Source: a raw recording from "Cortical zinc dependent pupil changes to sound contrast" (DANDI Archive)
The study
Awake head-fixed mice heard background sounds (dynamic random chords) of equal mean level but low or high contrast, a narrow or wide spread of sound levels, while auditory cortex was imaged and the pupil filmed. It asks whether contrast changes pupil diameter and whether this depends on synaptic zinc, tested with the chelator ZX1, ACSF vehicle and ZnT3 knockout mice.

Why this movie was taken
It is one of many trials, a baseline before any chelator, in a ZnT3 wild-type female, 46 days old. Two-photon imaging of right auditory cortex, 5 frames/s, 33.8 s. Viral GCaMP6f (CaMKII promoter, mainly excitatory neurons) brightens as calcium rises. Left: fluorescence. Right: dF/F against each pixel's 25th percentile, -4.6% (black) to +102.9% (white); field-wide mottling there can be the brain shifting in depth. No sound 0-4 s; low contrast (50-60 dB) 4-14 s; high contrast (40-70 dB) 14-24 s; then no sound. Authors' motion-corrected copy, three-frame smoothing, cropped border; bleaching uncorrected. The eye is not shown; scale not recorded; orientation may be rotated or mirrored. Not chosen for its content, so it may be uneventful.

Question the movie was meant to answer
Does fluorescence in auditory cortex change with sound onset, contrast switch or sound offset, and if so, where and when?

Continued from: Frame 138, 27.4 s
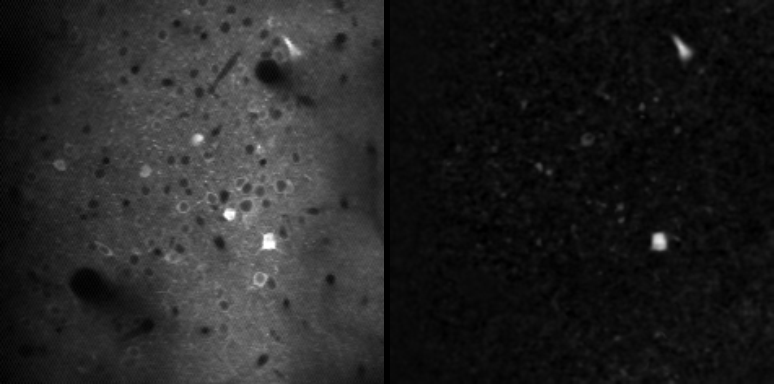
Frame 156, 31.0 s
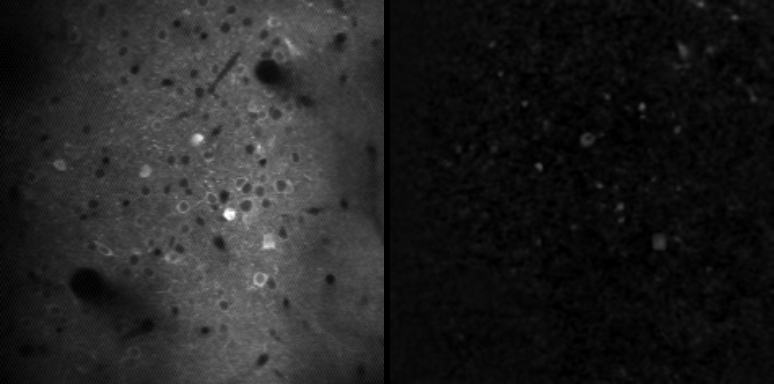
The first branched neuron falls quiet in the silence and its soma finally empties of calcium, dimming from about 80% dF/F at 28.0 s to a faint glow by 31.0 s, with no dendrites refilling. The second neuron's soma and tapering process fade over the same seconds. The upper ring and paired spots stay in place, so loss of focus explains little. Now that clipping no longer hides the decline, the first soma takes about 1.2 s to lose half its signal, with a short plateau near 29.6 s that may mark an isolated spike or two. A soma can therefore stay bright for seconds after a burst, probably through a large calcium load and buffering, so the long saturation seen earlier need not mean continued spiking throughout.

Short processes at the lower edge light at 28.4-28.8 s, also in raw fluorescence, and are gone by 29.2 s. The first neuron only dims meanwhile, so they probably belong to other cells. The second soma brightens slightly at the same time, perhaps a small event of its own.

At 31.0 s, faint segments appear near the second neuron and the upper edge, probably weak local activity since the plane holds. Neuropil remains flat, with no late population offset response.

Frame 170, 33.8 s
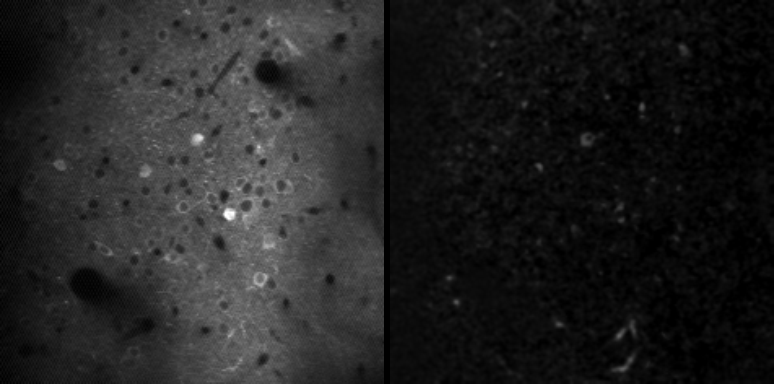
The trial ends with a few processes firing spontaneously in silence while the first branched neuron reaches baseline, its soma glow almost gone by 32.4 s. Processes at the lower edge light from 31.6 s, peak at 31.8 s and are gone by 32.2 s, then return at 33.4 s, are strongest near 33.6 s and remain bright at 33.8 s, also in raw fluorescence. Because that soma is only draining, they probably belong to another cell firing brief repeated bursts, although local dendritic spikes remain possible. This further weakens my earlier assignment of lower-edge processes to the first neuron.

The upper-edge segments peak at 31.2 s and are gone by 31.8 s, fitting brief local activity. Two spots beside the lower large vessel appear at 33.4-33.6 s together with the second lower-edge event, so they may be further branches of that cell. By 33.8 s, neuropil toward one side is slightly raised and the opposite side darker; regional activity or a slight tilt of the tissue could explain this.

Across the trial, neuropil rose briefly several times, around 4, 8, 18 and 24 s, but none of these rises clearly began at onset, switch or offset. The second neuron's burst remains the best offset candidate, and one trial cannot confirm it.

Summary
Auditory cortex excitatory neurons integrate thalamic and recurrent input, and spiking or strong dendritic input raises calcium that GCaMP6f reports. Here a few cells and processes fired large events, set among brief, small rises of the whole neuropil. In silence, a neuron beside the lower large vessel, probably pyramidal, fired at 2.4 s. One branched neuron then dominated, peaking at 7.8 s and 9.8 s in low contrast. It burst strongly at 13.6 s, refilled its dendrites around 15 s, and burst again at 18.0 s and around 22.6 s in high contrast. Calcium usually left thin dendrites first and soma last, fitting faster extrusion where membrane area is large for the volume. A second neuron, probably pyramidal, burst at 24.4 s, just after sound offset. The first cell's soma had almost emptied by 32.4 s, while lower-edge processes fired at 28.6 s, 31.8 s and 33.6 s. Neuropil rose about 10% near the upper field edge at 4.0 s, 2-5% over the upper and central field at 8.0 s, 4% field-wide at 17.8 s and 3% at 24.2 s. The imaging plane moved several times before about 10.6 s, then stayed near a new depth, so early and late frames sample somewhat different tissue.

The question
The movie answers this only partly. Fluorescence did change near some transitions, but nothing clearly started at one. At onset, neuropil along the upper edge peaked at 4.0-4.2 s, but was already rising by 3.6-3.8 s; the recorded pupil was also widest in the next two seconds (117% of its pre-sound mean), so arousal or movement may contribute. The field as a whole then fell about 4% by 5.2 s as the plane moved. At the switch, neuropil rose only about 1% from 13.6 to 14.6 s, no more than at other times. At offset, neuropil peaked at 24.2 s but began rising about 23.2 s. The largest field-wide rise, at 17.8 s, matched no transition. The branched neuron refilled its dendrites by 14.8-15.4 s, but it had burst before the switch. The second neuron rose at 24.2-24.4 s and is the best offset candidate, although processes near it lit by 24.0 s. A single trial cannot detect small averaged responses, separate pupil effects from sound, or test zinc.

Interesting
1. The branched neuron fired repeatedly from 7.4 s to about 27 s while nearby neurons stayed mostly quiet. Two bursts, at 7.8 s and 18.0 s, came with neuropil rises, but its strongest start, at 13.6 s, did not. It may be strongly driven by sound or shared input, have high intrinsic excitability, or be unhealthy from sensor overload. That it fired repeatedly is fairly certain; the cause is not. Repeated trials with long silent periods, then targeted patch recording, could separate these.

2. Its dendrites sometimes filled quickly (18.0 s) and sometimes more slowly and to a lower level (21.8-22.6 s). Spike bursts could explain the first and spaced spikes the second, with local dendritic spikes contributing. I am moderately sure of the difference, less of the mechanism. Faster multi-plane imaging with somatic recording would test it.

3. Lower-edge processes lit with the branched neuron at 13.6 s and 18.0 s, but one also fired at 21.6 s and 23.4 s out of step with its dendrites, and others at 31.8 s and 33.6 s as its soma emptied. They probably include another cell's dendrites, though branch-specific spikes are possible. My confidence is low; tracing a filled neuron in a volume stack would settle ownership.

